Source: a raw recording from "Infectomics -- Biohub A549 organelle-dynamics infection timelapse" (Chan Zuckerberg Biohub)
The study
Live A549 human lung adenocarcinoma cells carrying fluorescent reporters were imaged over time on Mantis, a combined label-free and light-sheet microscope, either uninfected or after infection with dengue or Zika virus (MOI 5 each). There are 81 fields per condition, one well each.

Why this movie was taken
It is one field of the uninfected control (well B2; no virus or vehicle added), part of a systematic collection for comparison with the infected wells; it was not chosen for what it shows and may be uneventful. Left panel: fluorescence, green = CAAX-mScarlet (plasma membrane), magenta = H2B-IFP (nucleus). Right panel: label-free phase of the same field, one plane. 0.260 µm per pixel. 11 frames, 120 min apart, from 5 h to 25 h after the other wells were infected (taking the archive's 'hours post perturbation' as the first frame). Fluorescence is a projection that may not span the cells' whole depth, shown with gamma 0.7 and fixed contrast; the brightest parts can saturate. Bleaching, drift and focus were not corrected. With 2 h between frames, fast events can be missed. Fields of one well can overlap, so they are not independent replicates.

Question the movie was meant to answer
How do the shape, arrangement, number and nuclei of A549 cells without virus behave over this period, as a reference for the infected wells?

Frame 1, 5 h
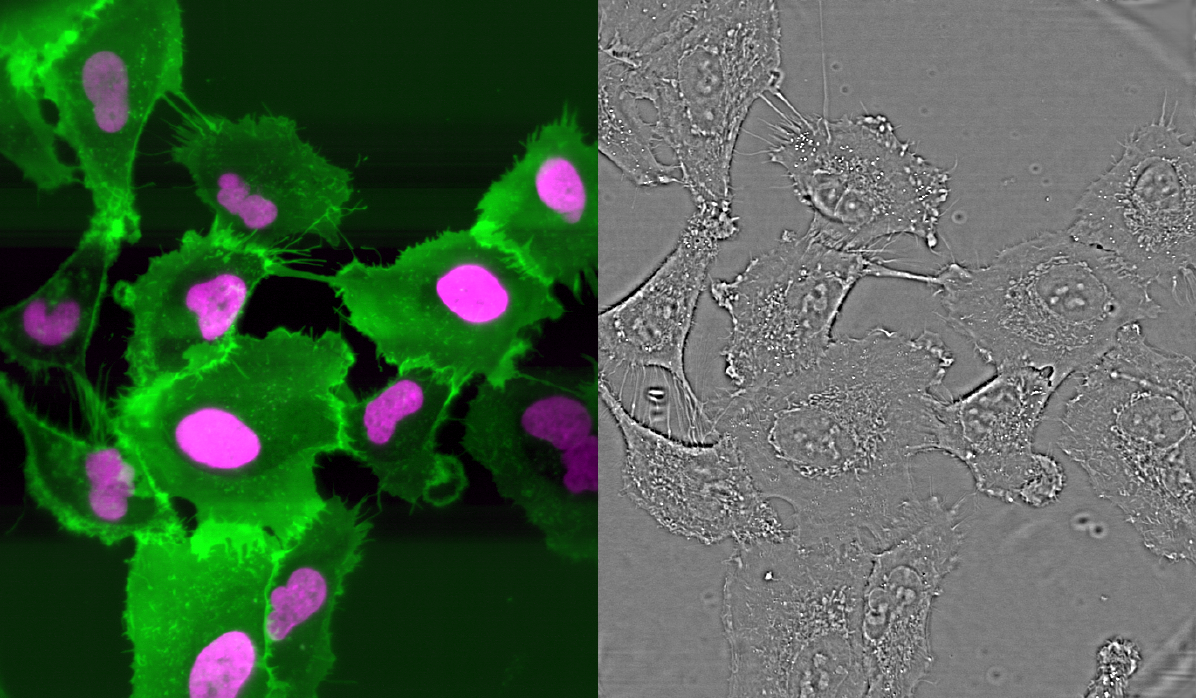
These A549 cells, an epithelial lung adenocarcinoma line, are growing as a loose, subconfluent sheet. CAAX-mScarlet is anchored by its lipid tail in the inner leaflet of the plasma membrane, so it traces ruffles, protrusions and contacts; H2B-IFP is built into nucleosomes and reports nuclear shape and, if cells divide, chromosome condensation. Such cells normally crawl by actin-driven protrusion and myosin contraction, hold neighbours through junctions, and divide roughly once a day in culture. Without virus, this field sets the baseline of movement, division, death and nuclear shape for judging dengue and Zika effects.

About a dozen cells are in view, well spread and apparently in interphase: none shows condensed chromosomes, and phase resolves nucleoli inside many nuclei. The cells touch in places but leave open substrate. Fringed, ruffled margins suggest active edges, while concave borders strung with thin fibres suggest cells under tension, probably retracting while still attached. CAAX signal brightens at contacts, where membranes likely overlap or fold. Nuclei range from smooth ovals to kidney-shaped and lobed, so irregular nuclei exist here without infection. H2B brightness also varies, probably mostly through reporter expression, so it cannot by itself indicate DNA content. A rounded, granular body without evident reporter signal may be a dead cell.

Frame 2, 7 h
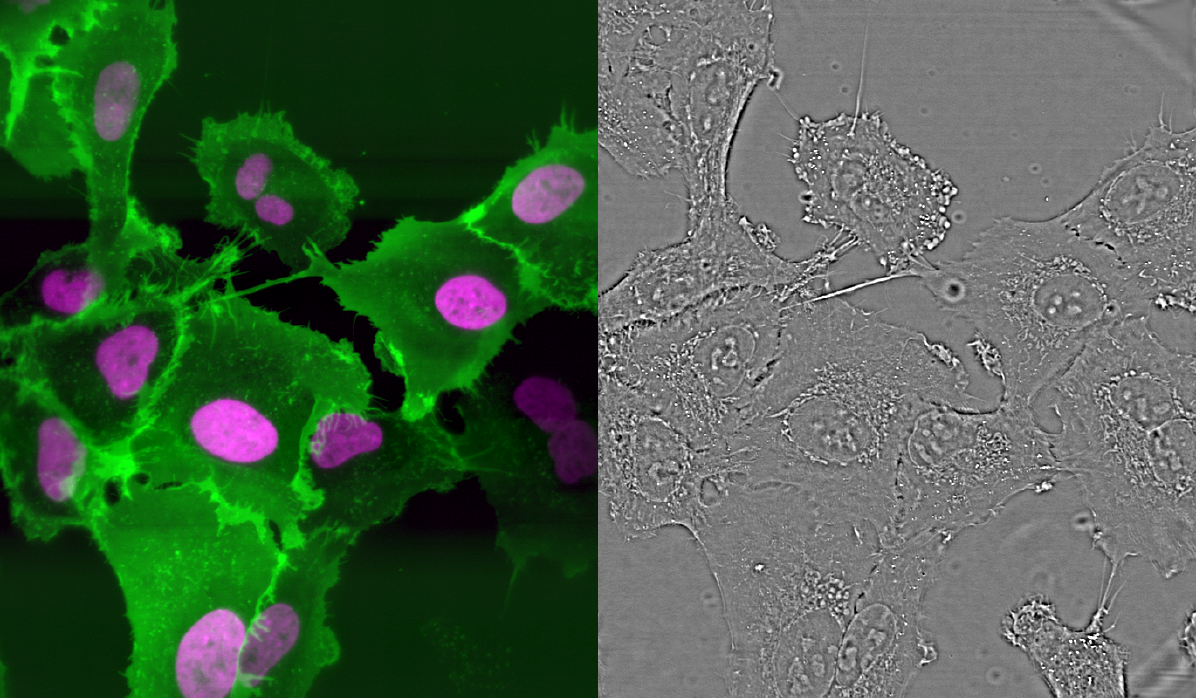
The cells are spreading and migrating into contact, closing much of the open substrate within the cluster. One cell with a triangular nucleus has moved more than a nuclear length toward its two neighbours, and the large central cell has extended into the space it left. This is probably actin-driven advance at free edges, with trailing adhesions releasing. A long membrane tether toward the cell across the gap fits stretched or incompletely released attachment. The small neighbour that looked retracted has flattened again, and CAAX-labelled folds now cross its nucleus, suggesting that the cells' margins overlap.

H2B shows no condensed chromosomes. The lobed nucleus of the isolated upper cell now appears as two separate bodies within one spread cell. With no furrow visible, a turned, deeply lobed nucleus or binucleate cell is likelier than recent division.

The granular body I called possibly dead is probably the edge of a living, reporter-poor cell: a spread, protruding cell now occupies that place.

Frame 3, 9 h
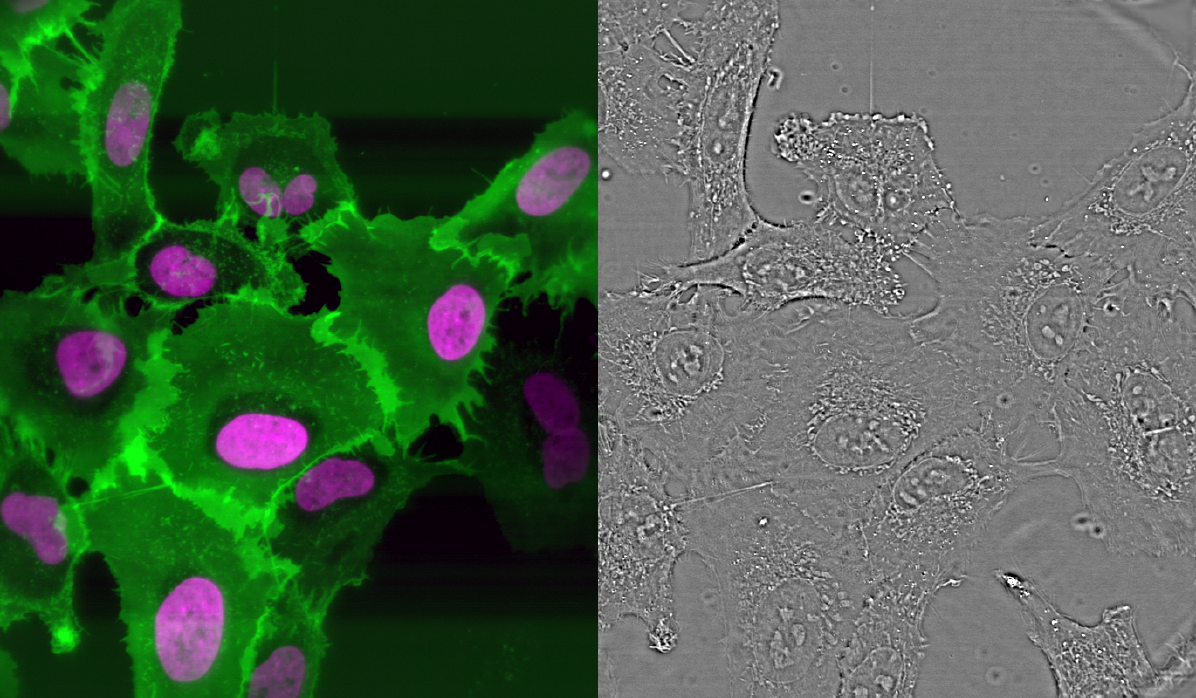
The cells are rearranging as well as closing gaps. The upper-left cell has pulled its nucleus nearly 30 µm into the opening between its neighbours, behind a ruffled front and ahead of a thin tail. This fits crawling in which protrusion leads, then actomyosin brings the nucleus and rear forward. The cell to the right has filled in where the tether ran and now meets the central cell along a broad, CAAX-rich, jagged band, probably overlapping lamellae. Conversely, the folds that crossed the small neighbour's nucleus have gone, leaving a narrow border, so membrane overlap here is reversible.

Nuclei deform without infection: the lower-left nucleus has become constricted, perhaps squeezed or pulled as its cell moves. The upper cell's two H2B bodies have changed orientation but remain together, which favours a binucleate cell, though a hidden chromatin bridge is possible. CAAX signal crosses them, but no clear border divides the cell. No chromosome condensation or fragmentation is visible in this snapshot.

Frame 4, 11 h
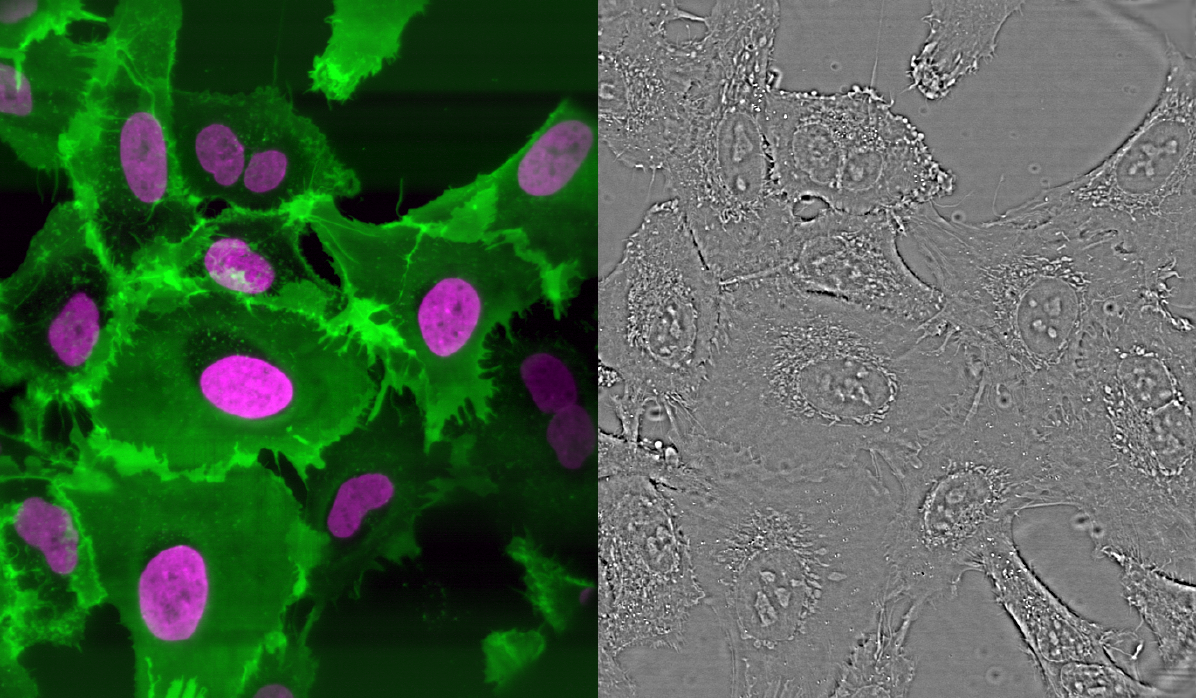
The sheet is shifting as its cells keep exchanging neighbours. The central cell has moved its nucleus about 15 µm toward the small upper neighbour, which has itself crawled a similar distance toward the right-hand cell, narrowing the gap between them to a slit. CAAX-rich folds now lie across the small cell's nucleus, probably where the advancing lamellae overlap. On its other side the central cell has parted from the kidney-nucleus cell, whose nucleus moved away. Closing one gap thus probably costs contact elsewhere, as new adhesions pull against old ones.

The paired-nuclei cell has crawled against the tall upper-left cell. Its two H2B bodies now appear as largely separate ovals, each outlined in phase, but a faint H2B-positive thread spans the cleft between them. They are therefore probably two nuclei joined by a thin chromatin bridge, the usual trace of chromosomes that failed to separate in an earlier mitosis.

The left cell's broad nucleus has narrowed, perhaps squeezed or turned, whereas the lower-left nucleus remains constricted. Another cell is extending a CAAX-bright protrusion into the open substrate above. No chromosome condensation is visible, so these rearrangements come from movement rather than any division seen here.

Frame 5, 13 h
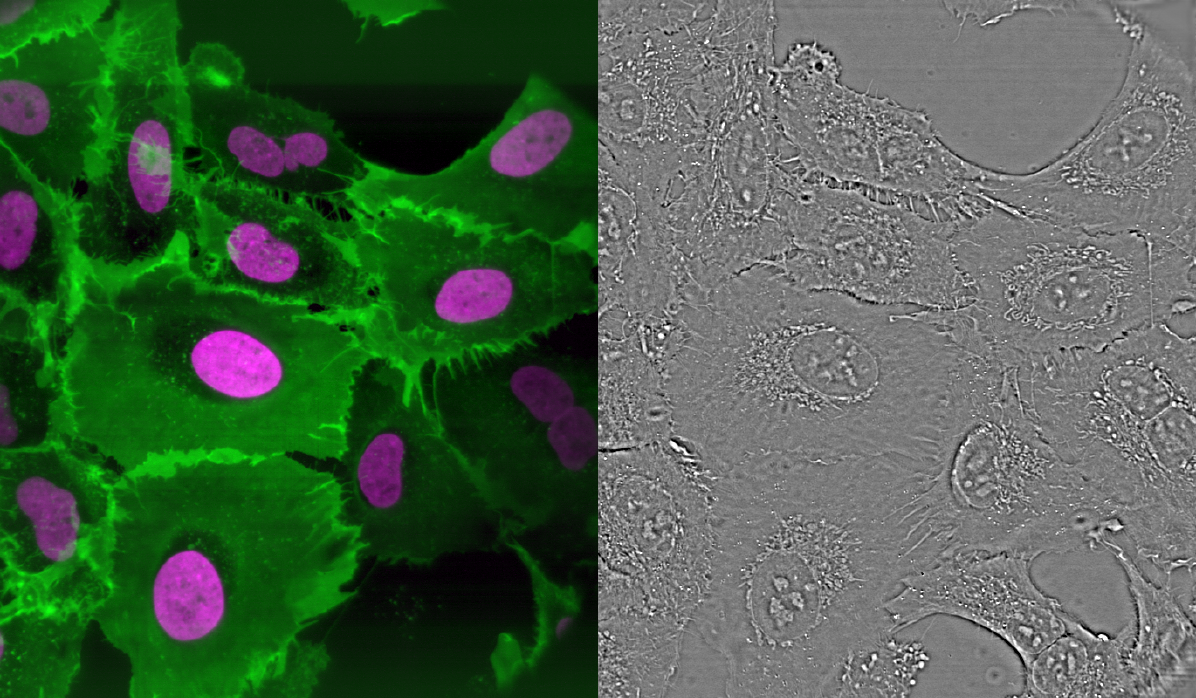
The sheet is tightening around its remaining openings as the cells convert loose overlaps into contacts. The slit between the small upper neighbour and the right-hand cell has largely closed, and the paired-nuclei cell now meets the upper-right cell. Its once-ruffled free margin has become smooth, forming with that cell a concave arc around the open substrate; a contractile actin bundle under tension probably shapes it. Parallel CAAX-labelled strands bridge the paired-nuclei and small cells, either interdigitating protrusions or retraction fibres.

The left cell's nucleus has apparently travelled about 30 µm up and outward, while the central cell and its neighbours occupy the vacated space. The large lower cell has spread toward the kidney-nucleus cell. A fringed CAAX patch now lies over the tall upper-left nucleus, probably a dorsal fold or overlapping lamella.

The paired nuclei touch again, with a small H2B-positive lobe between them and the fine H2B thread across their cleft now brighter. They thus look like two nuclei, or two large lobes, still linked by chromatin. No chromosomes are condensed.

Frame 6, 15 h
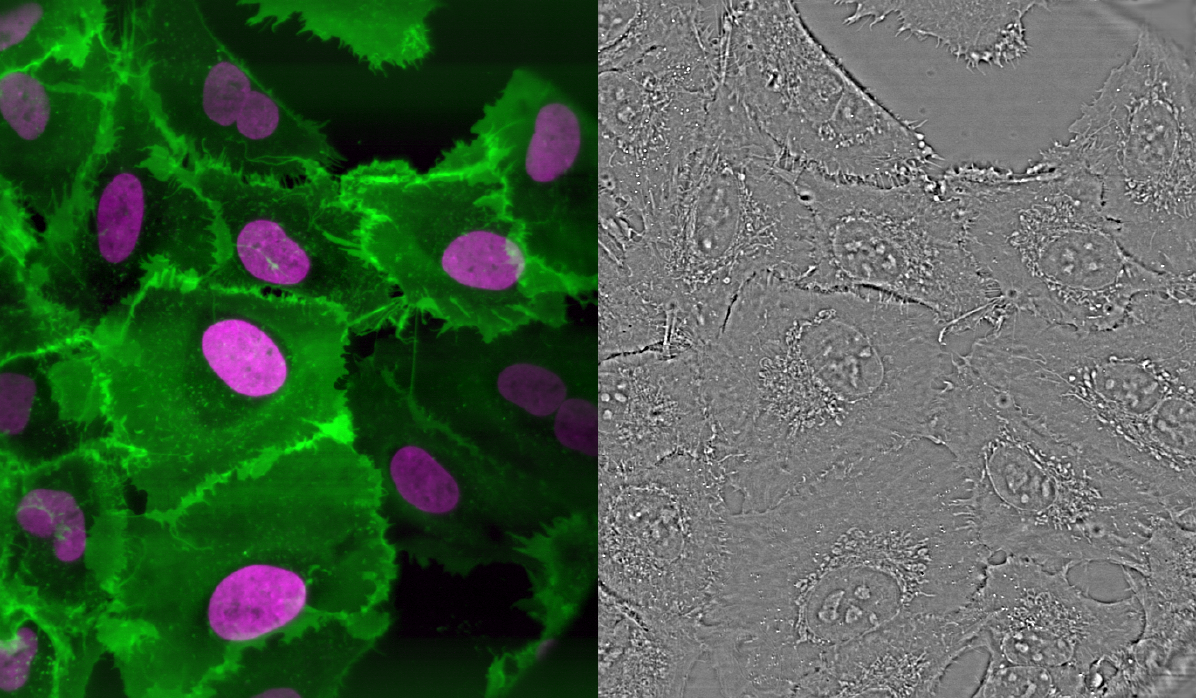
The sheet is remodelling the edge of its upper opening. The right-hand cell has advanced about 8 µm and now presents a CAAX-rich, ruffled margin where the paired-nuclei and upper-right cells had shared a smooth arc. The upper-right cell's edge is fringed again, so that tension was probably released there as protrusion resumed. The paired-nuclei cell keeps a straight, taut-looking side, though its nuclei have shifted about 16 µm away from the contact. Above, another cell is spreading into the same opening.

The central and lower cells have closed the gap at one end of their shared border, leaving a CAAX-rich band that is probably overlapping lamella. The lower nucleus has moved about 18 µm and turned roughly 70°, a sign that nuclei are repositioned within crawling cells. The kidney-shaped nucleus has become oval, so its indentation was reversible or depended on viewing angle; the lower-left nucleus remains lobed. The paired nuclei still touch, and their contact now hides any thread between them. No chromosomes appear condensed.

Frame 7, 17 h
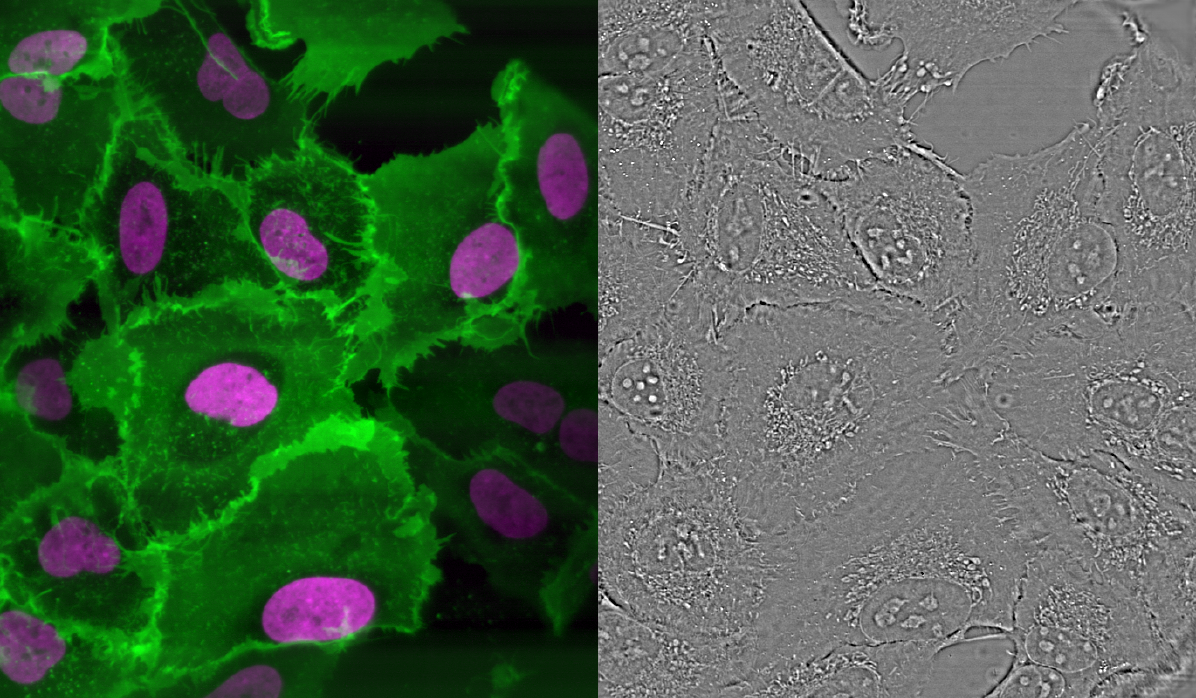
The sheet is redistributing its open space as some cells advance and others yield. The right-hand cell has spread a broad lamella over ground beside the upper opening that the upper-right cell held, while the upper-right cell has drawn back to a folded, CAAX-rich border; probably retraction of one freed substrate for the other. The opening's edge there has moved by no more than about 5 µm, so this is mainly an exchange of ground between neighbours. The top cell has spread against the paired-nuclei cell's once-free side. The paired-nuclei cell's tip has withdrawn, exposing the small neighbour, now compact and domed. That cell is probably contracting rather than rounding for mitosis, because its nucleus still shows nucleoli and uncondensed chromatin.

The lower cell has moved its nucleus about 16 µm and advanced its outer edge, while its CAAX-rich band against the central cell has widened, consistent with greater lamellar overlap. The adjacent dim cell has shifted its nucleus about 22 µm and helped fill the lower gap.

The central nucleus has gained a notch where granular organelles cluster in phase, so they or the cytoskeleton may be indenting it. No division is seen.

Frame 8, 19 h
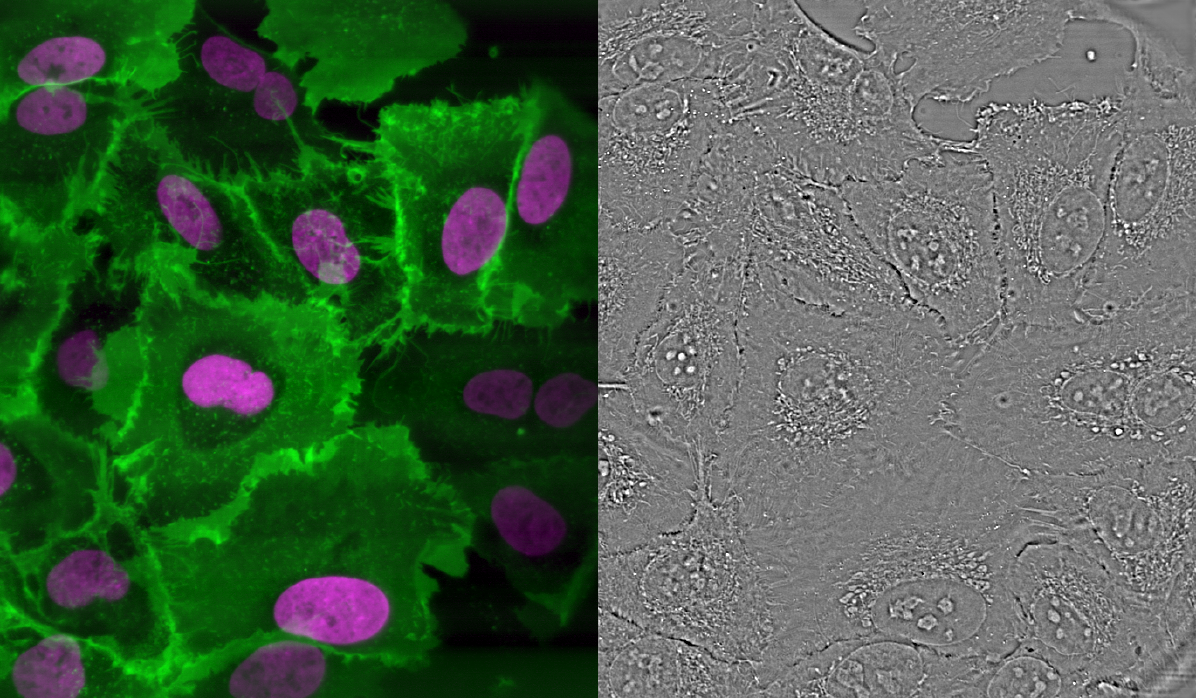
The right-hand cell is redirecting its movement toward the upper opening. Its ruffled front has advanced roughly 10 µm and its nucleus has followed by about 8 µm, while its broad lower lamella has withdrawn, leaving a compact, almost rectangular cell with a straight, CAAX-rich side. Protrusion at one end with contraction elsewhere would explain this; strands between it and the small neighbour are probably retraction fibres or filopodia. Dim cells now occupy the vacated ground, so the sheet stays nearly continuous below.

The small neighbour has flattened again, its phase halo fading, which supports transient contraction rather than mitotic rounding. The tall upper-left cell has moved its nucleus about 12 µm toward it.

The paired nuclei have drawn apart to a narrow contact, favouring two nuclei over one lobed nucleus; with a chromatin thread seen between them earlier, they may still be joined. The central nucleus has become waisted, yet granular organelles now ring it, so pressing by one local cluster looks less likely. No condensed chromosomes are visible.

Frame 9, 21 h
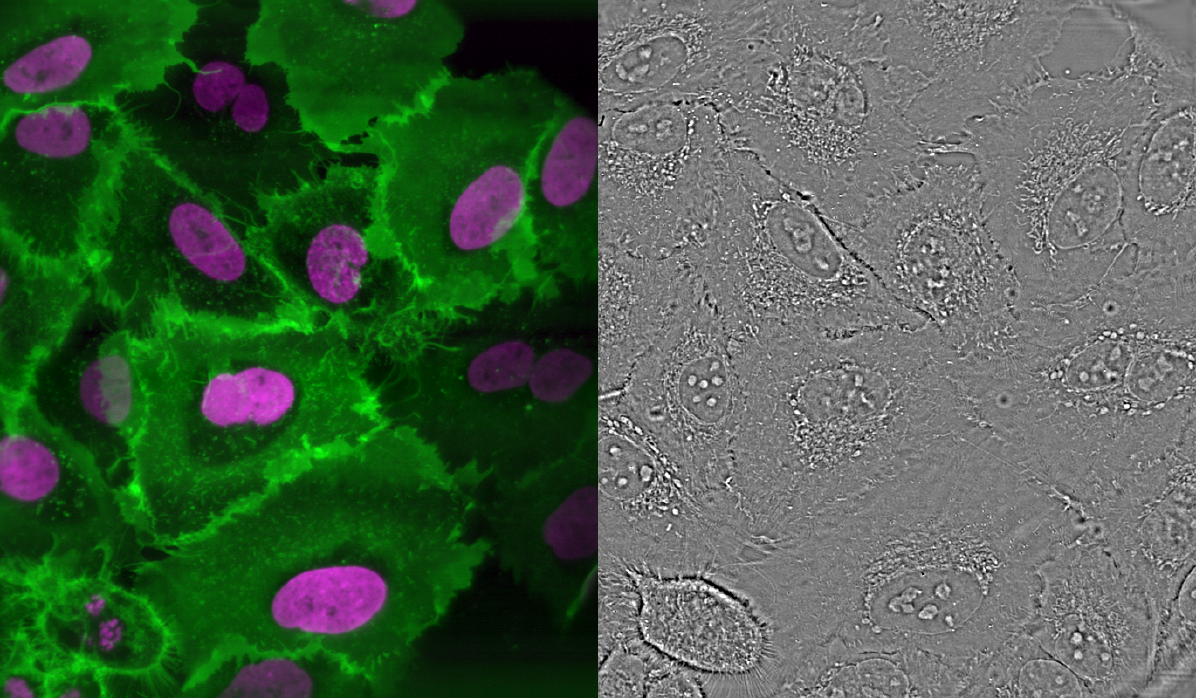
Two cells at the sheet's lower-left corner have left interphase, the first divisions in this field. The lower-left cell has rounded into a domed body with a sharp phase border, still tied to its surroundings by CAAX-labelled retraction fibres. Its lobed nucleus is no longer outlined in phase, and H2B now forms separate clusters of small, dense clumps, as expected of condensed chromosomes after nuclear-envelope breakdown. The clumps hold only about a quarter of the H2B signal its nucleus had at 19 h, probably because the projection misses much of the taller cell; apoptosis remains possible, though no obvious blebbing or shrivelling supports it. Just beside it, the corner cell, whose single large nucleus was in interphase at 19 h, has apparently already divided: two small H2B bodies about 14 µm apart lie in two small cells with a phase border between them. The frame's edge cuts them, so this division is probable rather than certain.

Elsewhere, the upper opening has largely closed. The right-hand cell has lost its straight side and spread until its front meets the top cell, while the small neighbour has extended into the remaining slit. The compact rectangular shape was therefore transient. The small neighbour's nucleus is now notched facing the right-hand cell's lamella, and its H2B has become more mottled. The paired nuclei still touch narrowly.

